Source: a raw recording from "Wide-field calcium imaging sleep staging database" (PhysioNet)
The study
A collection of GCaMP recordings from 12 mice at 16.81 Hz, divided into 10 s epochs that the authors scored as wake, NREM sleep, REM sleep or artefact. As its name says, the database concerns sleep staging from wide-field calcium imaging.

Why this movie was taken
It is one recording of many, from mouse Ms5. This minute was chosen to include a change of state if there was one, not for anything visible. It shows the whole dorsal cortex, front apparently up, as processed by the authors; GCaMP reports calcium and single cells are not resolved. Mid-grey is baseline, white +1.1%, black -1.1%; outside the brain is black. One contrast is used throughout, set separately for each movie. Authors' scores: 0-10 s awake, 10-30 s NREM, 30-40 s awake, 40-50 s NREM, 50-60 s awake. No stimulus is mentioned. There are 504 frames over 0-60 s, each the mean of 2, enlarged 4-fold. The whole-brain mean appears to have been removed, so shared slow waves are hidden and regions can look opposed. Scale and exact genotype are not given.

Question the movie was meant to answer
Does the pattern of cortical calcium signal differ between epochs scored awake and NREM sleep, and if so where and how?

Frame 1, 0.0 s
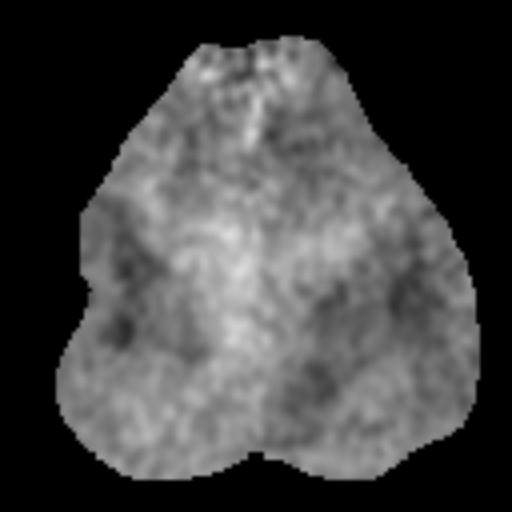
The dorsal cortex of a mouse is a sheet of linked areas in two mirrored hemispheres: frontal and motor cortex toward the nose, somatosensory cortex (limbs, whiskers) in the middle and to the sides, retrosplenial cortex along the posterior midline, and visual cortex at the back. GCaMP brightens when spiking and synaptic input raise calcium, so each patch pools the activity of many cells and their processes. In other work, waking cortex under cholinergic and noradrenergic drive shows varied, area-specific activity, whereas in NREM, as that drive falls, neurons alternate between firing and silence in slow waves that cross large areas. The experiment asks whether this difference appears in the regional pattern; with the whole-brain mean apparently removed, only departures from the shared signal can be read.

The mouse is scored awake. Medial cortex around the middle of the midline, probably medial motor, limb and parietal territory, sits modestly above the mean, while lateral cortex, probably whisker and neighbouring sensory areas, sits below it on both sides. That rough symmetry fits callosal and shared thalamic coupling. A posteromedial low is clearer in one hemisphere, so the match is imperfect. Fine frontal mottling is probably noise or vessels. One frame cannot establish state.

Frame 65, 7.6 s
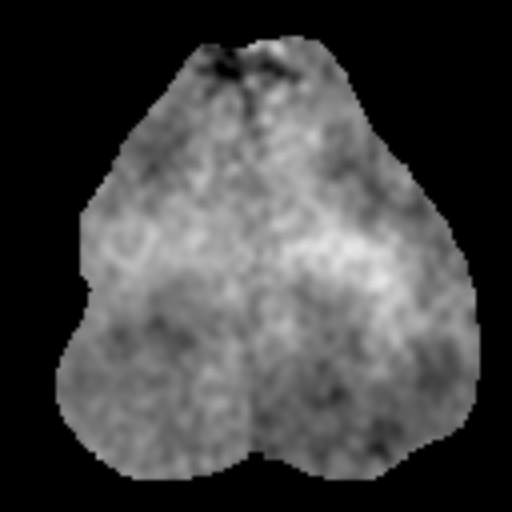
The waking cortex keeps handing activity from one set of areas to another within fractions of a second. Limb and motor cortex surges at 0.4 s, chiefly in one hemisphere. By 0.6-0.9 s visual cortex rises on both sides while whisker cortex sits low on both sides, a brief back-high pattern in waking. The limb high flashes again at 1.2 s, mainly in the same hemisphere. By 2.5 s somatosensory cortex is low on both sides. A bilateral sensorimotor high then jumps up within about 0.1 s near 3.4 s, and surges again at 5.8 and 6.8 s, when it is strongest. By 7.6 s it extends farther laterally in one hemisphere, toward probable whisker cortex. Visual cortex in that hemisphere stays low from about 3.5 s.

The paired changes fit callosal and shared thalamic coupling; the uneven ones suggest each hemisphere also has its own drive. Brief movement or whisking could recruit sensorimotor cortex, but behaviour is not shown. The posterior low may only mean visual cortex rose less than the removed mean. The dark frontal pole follows vessel-like lines, so blood or motion is likelier there than neuronal silence. This is a waking reference for the NREM epochs ahead.

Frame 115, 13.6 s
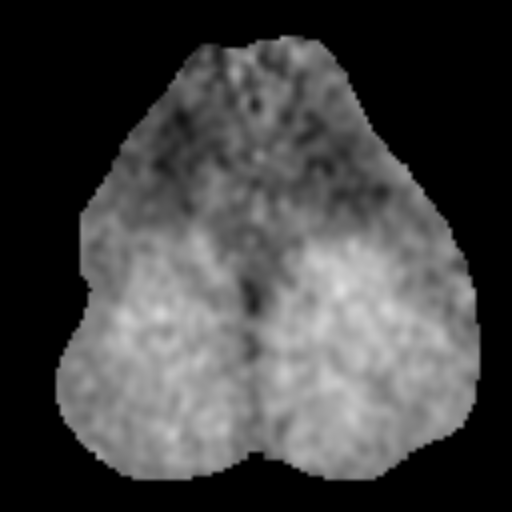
The cortex shifts from patchy, partly one-sided activity to a large, nearly symmetrical front-back alternation, at about the time the scoring changes from awake to NREM. Motor and adjoining limb somatosensory cortex already rise together as a modest band at 9.7 s. They climb through 10.6 s to a peak at 11.1 s, when frontolateral motor cortex stands about 0.9% above the mean in both hemispheres while visual cortex lies about 0.5% below it on one side and 0.9% on the other. Limb cortex dips briefly at 11.3 s and rises again, and the pattern fades by 12.5 s. It then reverses in steps: probable whisker and neighbouring somatosensory cortex rises on both sides near 13.0 s, frontal motor cortex falls, and by 13.4-13.6 s visual cortex has joined a broad posterior high.

This fits NREM slow waves, in which linked populations fire and fall silent together. The staged reversal could be spread through corticocortical and thalamic links, but separate activations or mean removal could produce the same order. A movement or brief arousal could also explain the motor rise, since 10 s scores cannot time the transition. The narrow midline low probably reflects the sagittal sinus.

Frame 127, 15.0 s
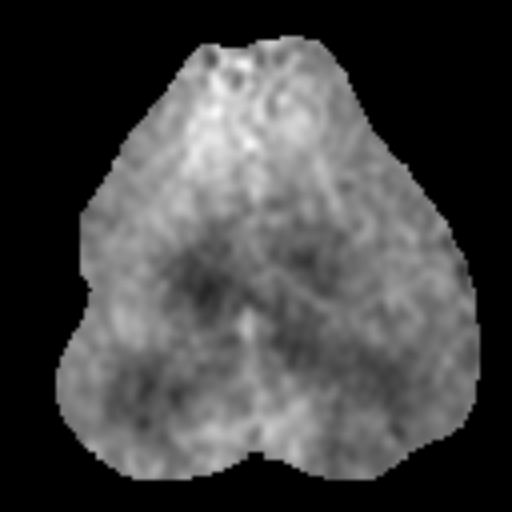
The cortex brings frontal and motor areas back above the mean, but by passing through several regional patterns rather than a simple front-back swing. By 13.8 s the frontal low has eased, and medial cortex is low between two matched highs in probable whisker and limb somatosensory cortex. From 14.1 to 14.3 s the low occupies medial motor, limb and anterior retrosplenial cortex on both sides, and weakens by 14.6 s. Frontal and motor cortex then rise within about 0.5 s, unevenly, while limb-parietal and lateral visual cortex sit low.

This pace and bilateral spread suit NREM slow waves, in which areas enter active and silent states at different times, probably through corticocortical and thalamic links. The low relocates from frontolateral to medial cortex, but a travelling wave is not proven, because mean removal could shift the apparent boundaries. One lateral sensory patch stays high in a single hemisphere, so local activity persists.

The midline low broadens into cortex, then turns bright posteriorly, so a sinus alone does not explain it.

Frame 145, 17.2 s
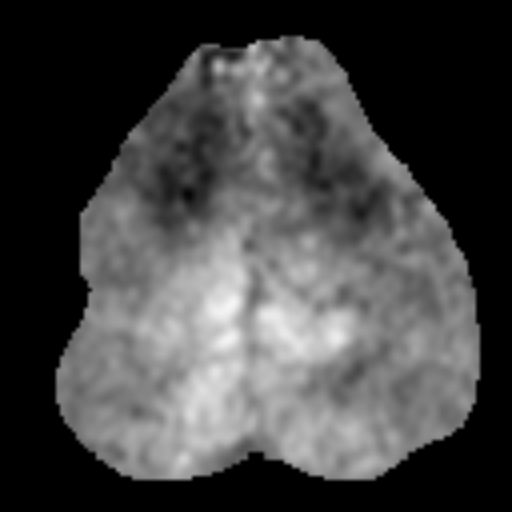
The NREM-scored cortex returns to a front-low, back-high arrangement like the one at 13.6 s, but the posterior high is now more medial. The frontal high fades by 15.4 s and whisker-region somatosensory cortex leads instead, most clearly on both sides at 16.1 s, while medial limb-parietal and lateral visual areas sit low. After a weak phase, a band of medial frontal and motor cortex rises by 16.8 s between low flanks. Within the next 0.4 s, frontolateral motor cortex drops sharply and retrosplenial, parietal and medial limb cortex rise on both sides, as a longer strip in one hemisphere.

This order suggests that a sensory network and then a midline network become active in turn, probably through corticocortical and thalamic links. The medial shift resembles the front-to-back spread described for slow waves, but separate activations or mean removal could also produce it. The frontal low may mean firing stopped there, or only that it rose less than the rest.

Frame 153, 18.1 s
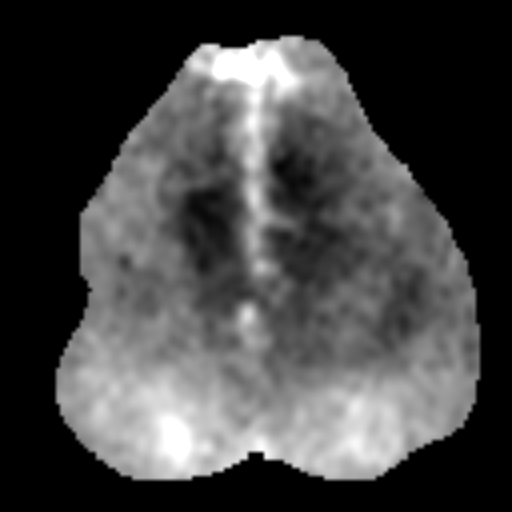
The NREM-scored cortex passes activity backward through both hemispheres in under a second, with a relative low following behind. Medial limb, parietal and retrosplenial cortex lead at 17.3 s. The high then spreads laterally into somatosensory cortex by 17.7 s and settles in visual cortex by 18.0 s, stronger on one side. The low starts in frontolateral motor cortex, fills medial motor cortex, and reaches limb and parietal territory by 18.1 s as lateral frontal cortex recovers.

This ordered sequence supports a front-to-back slow wave better than the earlier swings did. Probably each region enters a silent state after its active phase, through corticocortical and thalamic links, though staggered local activations remain possible.

The bright midline and its fine side branch follow the sagittal sinus and a vein, so they are unlikely to be firing. Tissue that does not share the cortical signal would brighten if a falling mean were subtracted, perhaps betraying a hidden widespread decline; blood or motion could also contribute.

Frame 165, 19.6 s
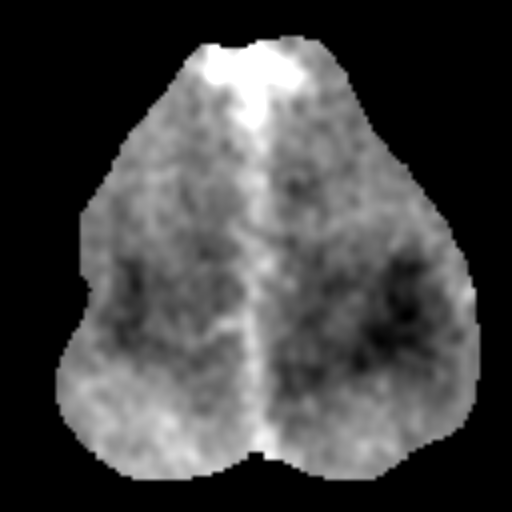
The cortex now slows: medial motor and limb areas stay below the mean until about 18.8 s, while visual cortex stays high on both sides. Motor cortex then recovers over roughly 0.7 s, and the low becomes strongest in posterolateral somatosensory cortex, probably whisker territory, deeper in one hemisphere and reaching parietal cortex there by 19.6 s. Visual cortex fades toward the mean.

The lateral low was already faint at 18.1 s and deepens in place, from about 0.4% to 0.8% below the mean in the hemisphere where it is stronger. So whisker cortex sinks gradually for over a second while motor cortex is climbing back. The trailing low has not clearly crossed visual cortex, so the front-to-back passage is not complete. Whisker cortex may enter its quiet phase later than motor cortex, but its drift is slower than the motor drop near 17 s, so slowly changing blood or a rising mean elsewhere could also draw it down.

The sinus, frontal pole and branching veins stay bright for over a second. This fits a prolonged, shared fall in cortical calcium hidden by mean removal, as a long NREM silent phase might cause, but slow blood changes remain possible.

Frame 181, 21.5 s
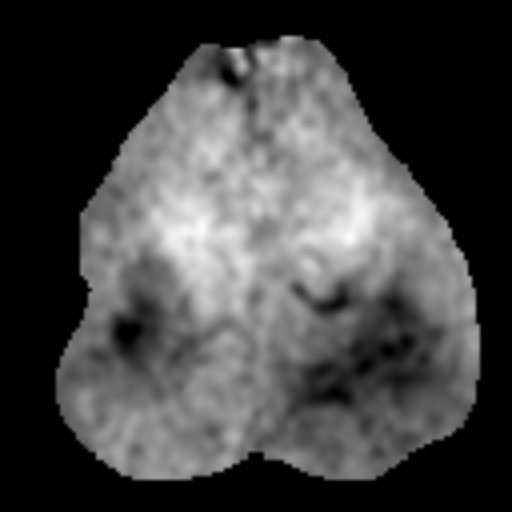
The NREM-scored cortex brings its limb sensorimotor areas back into activity while lateral somatosensory cortex, probably whisker territory, passes through the bottom of a slow trough. Medial limb and adjoining motor cortex rise from about 20.2 s, and by 21.5 s form a bright, nearly matched pair. The lateral lows keep deepening to about 20.5 s, reaching 0.7% below the mean on one side and 1.0% on the other, then begin to lift. They stay in place, narrowing to a compact focus in one hemisphere and stretching toward parietal cortex in the other. Visual cortex fades toward the mean, lower on the side with the broader low.

A descent of more than two seconds is too slow for one slow-wave silent phase. The lateral areas may be missing several active phases, or simply rising less than the mean. Blood is a third possibility: a curved vessel beside the limb high darkens over these same seconds, and dark branching lines lie within the broader low.

The sinus loses its brightness by about 20.9 s and its frontal end then darkens. A hidden shared decline that is ending could do this, but so could the same slow vascular change, so the sinus alone cannot separate them.

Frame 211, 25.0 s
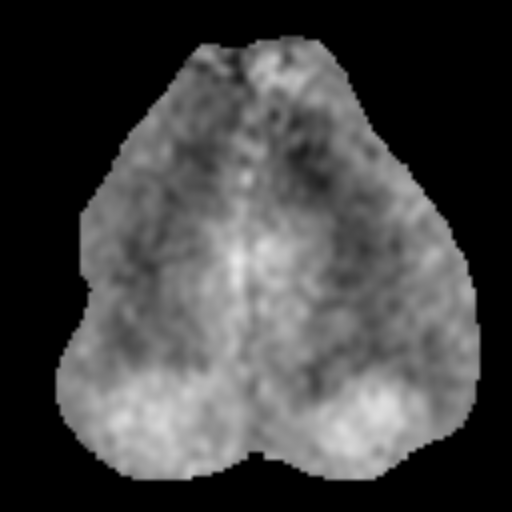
The NREM-scored cortex passes through a weakly differentiated phase, switches frontal cortex on twice, then returns to its front-low, back-high arrangement. The limb and motor high collapses by 22.1 s and partly recovers at 22.7-23.1 s. Frontal and medial motor cortex then jump to about 0.5% above the mean on both sides at 23.3-23.4 s, drop back by 23.7 s, and rise again from 23.8 to 24.2 s. Medial cortex joins at 24.3-24.5 s. Within the next 0.7 s, frontal motor cortex falls to about 0.6% below the mean on both sides while visual cortex rises as a matched pair, with medial limb cortex also high.

The paired frontal bursts, each lasting a few tenths of a second and about half a second apart, suit NREM active phases shared through callosal and thalamic links. Mean removal still hides whether the quiet between them was local or general. The returning posterior high suggests a favoured network pattern.

Lateral somatosensory cortex stays relatively low until 24.6 s, then weakens. Five seconds is too long for one silent phase, so weaker participation or slow blood changes fit better. The curved vessel stays dark until about 23.4 s, after the limb high has gone, supporting a vascular contribution.

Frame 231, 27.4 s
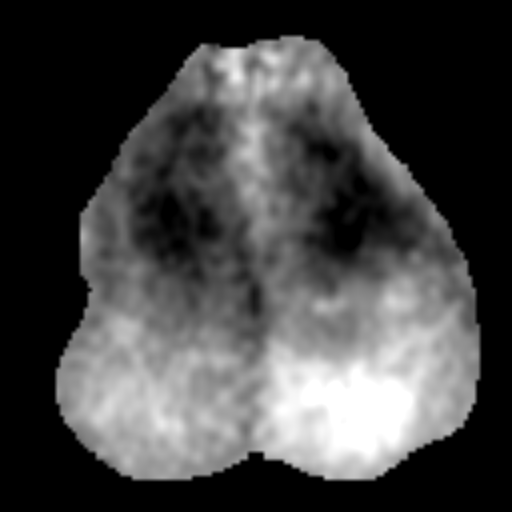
The NREM-scored cortex repeats its front-back opposition several times and ends with the strongest so far. Medial limb and adjoining motor cortex are high as a matched pair at about 25.2 s and fade by 25.9 s, as retrosplenial and visual cortex rise. Medial motor cortex recovers by 26.5 s, more in one hemisphere, while medial limb-parietal cortex drops. Frontolateral motor cortex is low at 25.1-25.3, 26.1, 26.8 and 27.4 s, and partly recovers in between. The last drop, with anterior somatosensory cortex, deepens within about 0.1 s and is brief: most of it falls between 27.3 and 27.6 s. It is probably a shared entry into a silent phase through callosal and thalamic links. Repeats 0.6-1 s apart fit NREM slow waves better than one long silence.

Visual cortex stays high for nearly two seconds in one hemisphere while the other fades, and both flash together at 27.4 s. Local drive, perhaps thalamic or recurrent, may add to bilateral coupling, though slow blood changes could hold up one side. Posterolateral somatosensory cortex rises too, within about a second of 24.6 s, so its weak participation was temporary.

By 27.1 s the sinus is bright anteriorly but dark posteriorly, so it does not report one shared signal; blood probably contributes.

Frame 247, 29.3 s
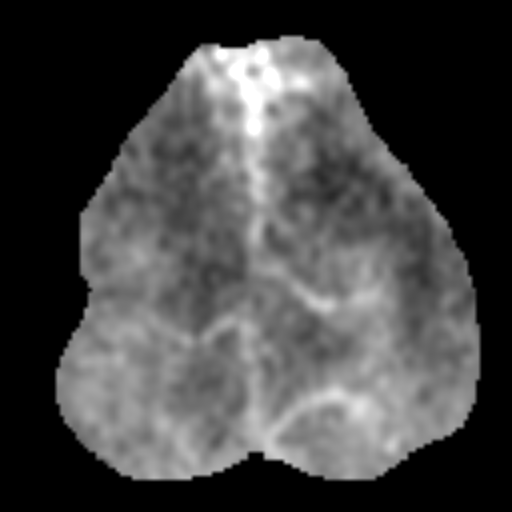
The NREM-scored cortex moves its low from motor to medial parietal cortex, with motor cortex dipping again along the way. Frontal motor and anterior somatosensory cortex recover on both sides within about 0.4 s, by 27.8 s. By 28.2-28.4 s the low lies in medial limb, parietal and probably anterior retrosplenial cortex, deeper in one hemisphere. Motor cortex dips again at 28.6 s, mainly in the other hemisphere. The medial low is deepest at 28.8 s, almost 1% below the mean on its stronger side, when frontal cortex is back at the mean. It weakens by 29.3 s as motor cortex dips once more. This order resembles the backward passage of the low near 18 s and recurs on a scale of about a second, which fits slow waves whose silent phase reaches posterior-medial cortex later; separate regional recoveries would look similar.

Visual cortex stays high in the same hemisphere, strengthens at 28.1-28.6 s, then fades. A curved vessel supplies most of what remains there by 29.3 s, so the late brightness is weak evidence of firing.

From 28.5 s the sinus and veins in both hemispheres brighten together. A shared calcium fall hidden by mean removal could do this, as could slower blood changes. The weak regional contrast at the end cannot distinguish shared quiet from shared firing, or mark an awakening.

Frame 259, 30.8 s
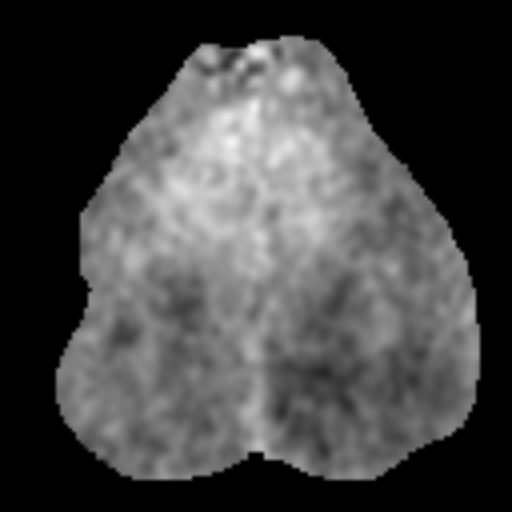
The cortex drops its silent-phase-like pattern, flickers between weak arrangements, then brings frontal and motor areas above the mean as the scoring changes from NREM to awake. Motor and limb cortex are low until 29.5 s, and most regions sit near the mean at 29.6-29.7 s, but frontal cortex dips again at 29.9 s. Medial limb and parietal cortex lead modestly at 30.0 s, with anterolateral lows on both sides. After weak contrast, frontal and motor cortex rise together within about 0.3 s, while parietal, retrosplenial and visual cortex fall, more deeply in one hemisphere.

The sinus pales with the first motor recovery but brightens again one frame later, at 29.9 s, and fades only gradually afterwards. A fast flicker on a slow decline does not mark a single moment when shared firing resumed; a slow vascular change, motion and quick shared calcium fluctuations could each contribute. Arousal may be raising cortical firing, or this may be another NREM active phase. The frontal high could reflect waking motor drive, but it resembles the one at 10.6 s, so it does not identify waking alone.

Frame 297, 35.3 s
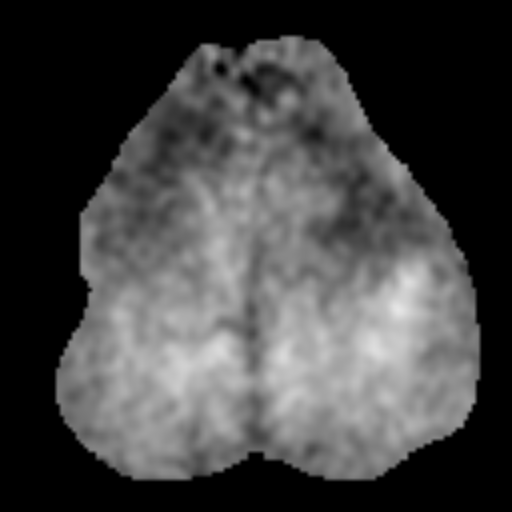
In its awake-scored epoch, the cortex first favours midline activity for about three seconds, then swings abruptly to a front-low, back-high pattern. Limb and motor cortex peak as a matched pair at 31.6-32.0 s, while visual cortex dips, more deeply in one hemisphere. By 33.0-33.8 s the high has become a fading bilateral medial strip from motor to retrosplenial cortex. Lateral somatosensory cortex, probably whisker territory, rises separately in the hemisphere with the deeper low. Frontal motor cortex then flares on both sides at 34.7-34.9 s and falls within about 0.4 s, so that by 35.2-35.3 s frontolateral motor and anterior somatosensory cortex lie below the mean on both sides while parietal, retrosplenial and visual cortex are high.

The slow medial phase could reflect arousal, perhaps with movement. The rapid frontal rise and fall looks more like a slow-wave active phase followed by silence, so the mouse may be drowsy despite the score; front-back opposition is not specific to NREM scoring. The sinus is now dark, unlike near 18 s and 28 s, so a posterior rise lifting the removed mean is as plausible as frontal silence. Blood may contribute: a curved vessel is darkest near 31.7 s, during the limb high, and gradually lightens after 33 s.

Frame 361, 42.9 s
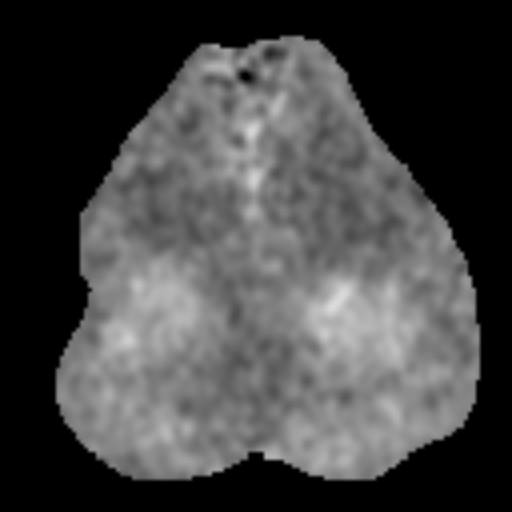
While still scored awake, the cortex repeats its front-back opposition about once a second, then gives it up before the NREM score begins at 40 s. Frontal motor cortex is back at the mean by 35.6 s, low on both sides at 36.0-36.5 s, near the mean again at 36.8 s, and lowest at 37.4-37.5 s, about 0.8% below it on one side and 0.5% on the other. Limb cortex shares the second low but is briefly high as the third develops. By 37.8 s medial motor cortex has recovered while lateral lows remain, and by 39.1 s both have largely gone.

This pace and bilateral spread suit slow waves grouping frontal populations, so drowsiness or local silent periods within an awake-scored epoch are plausible. Electrical recordings would be needed to show them. The opposition is no stronger than in early NREM, but it shows that its presence alone does not mark the scored state.

Limb and posterior somatosensory cortex, probably with parietal cortex, then form paired highs, while visual cortex holds a separate low in each hemisphere from about 38.1 to 41.2 s, across the scored change, and returns to the mean by about 42 s. The somatosensory pair is bright at 42.2-42.7 s and paler at 42.9 s. Shared thalamic or callosal drive could pair these changes, although mean removal could exaggerate them.

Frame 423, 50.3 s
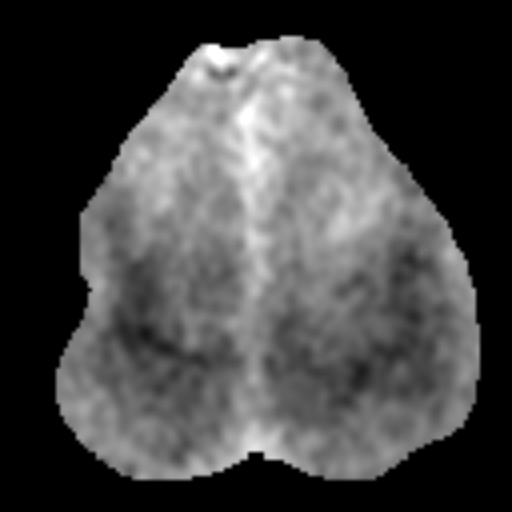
The NREM-scored cortex sets high lateral somatosensory cortex against low medial cortex, while frontal motor cortex swings quickly on top. By 44.1 s probable whisker cortex is high on both sides, more so in one hemisphere, while limb, parietal and retrosplenial cortex fall along the midline. Frontal motor cortex then drops sharply to about 0.75% below the mean on both sides at 44.9 s and rebounds above it by 45.2-45.3 s. It falls again at 46.5 and 47.6 s. Limb cortex stays low throughout, from about 43.5 to 48.5 s. Contrast nearly vanishes by 49.1 s, and by 50.3 s, as awake scoring starts, frontal cortex leads modestly over paired posterolateral lows.

The frontal reversal, over 1% within half a second and in both hemispheres, suits an NREM slow wave passing from silence to firing through callosal and thalamic links. The five-second limb low is too long for one silent phase. A curved vessel brightens as the limb low deepens, is brightest at 45.5-47 s and fades as the low lifts, so slow blood changes may contribute to it. The midline is still dark when the vessel brightens, so a removed shared decline cannot explain both.

The final pattern resembles both 10.6 s and 30.8 s, so it does not identify waking.

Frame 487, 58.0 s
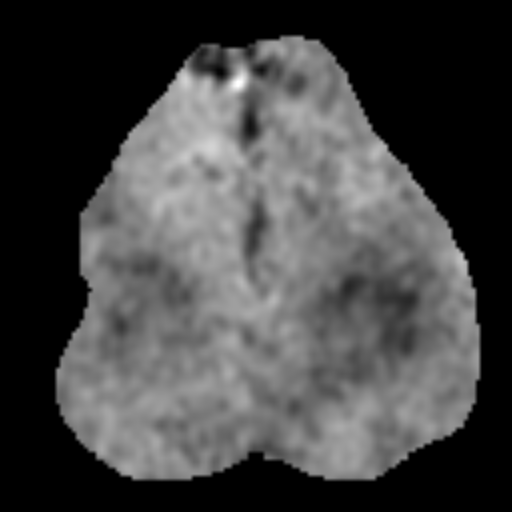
The awake-scored cortex keeps medial areas active relative to lateral somatosensory cortex, probably whisker territory, while the leading area changes. Limb and motor cortex peak as a matched pair near 51.5 s and fade gradually until 53.6 s. Parietal and retrosplenial cortex then flare at 53.7-53.8 s as frontal cortex dips on both sides. After weak contrast, motor cortex rises from 56.0 s and limb cortex leads at 56.3-57.0 s, while visual cortex drops, far more deeply in one hemisphere. The high then moves forward: by 57.6 s limb cortex is back at the mean and frontolateral motor cortex leads, more in one hemisphere, over paired posterolateral lows. It is still raised, unevenly, at 58.0 s.

The medial lead and one-sided posterior dip resemble 31-34 s, so arousal or movement may favour this arrangement through thalamic and neuromodulatory drive. The shift from limb to frontal motor cortex could follow a movement, but behaviour is not shown. Limb highs with lateral lows also appeared at 21.5 s in NREM, so this is no clean wake signature, and any difference in shared slow waves would be hidden by mean removal.

Bright branching lines at 55.5 s and the broken dark midline at 58.0 s follow vessels, so blood or motion is likelier there than firing.

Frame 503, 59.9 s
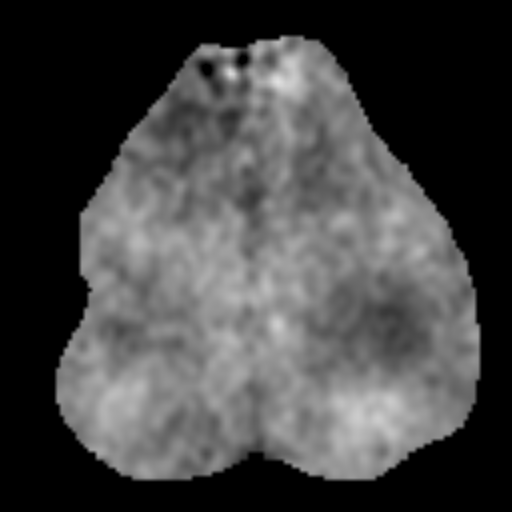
The awake-scored cortex ends by returning to a front-low, back-high arrangement, this time begun mainly in one hemisphere. Until 58.6 s frontal and motor cortex stay slightly above the mean, over paired lows in posterolateral somatosensory cortex, probably whisker territory. Within the next 0.3 s, frontolateral motor cortex drops in one hemisphere, joining the lateral low there. By 59.5 s this low reaches medial motor cortex while the lateral part recovers; the opposite motor cortex dips only weakly. Visual cortex rises first and most in that opposite hemisphere, whose lateral low persists throughout.

The lateral-to-medial frontal order recalls 18 s in NREM, but its one-sidedness suggests weak callosal recruitment or separate local drive. Local silence in a drowsy cortex is possible, as is a one-sided movement; neither is shown. Fine vessel-like lines at 59.3 s mean blood or motion may contribute.

This recurrence in awake scoring again argues that regional pattern alone does not separate the states in this minute.

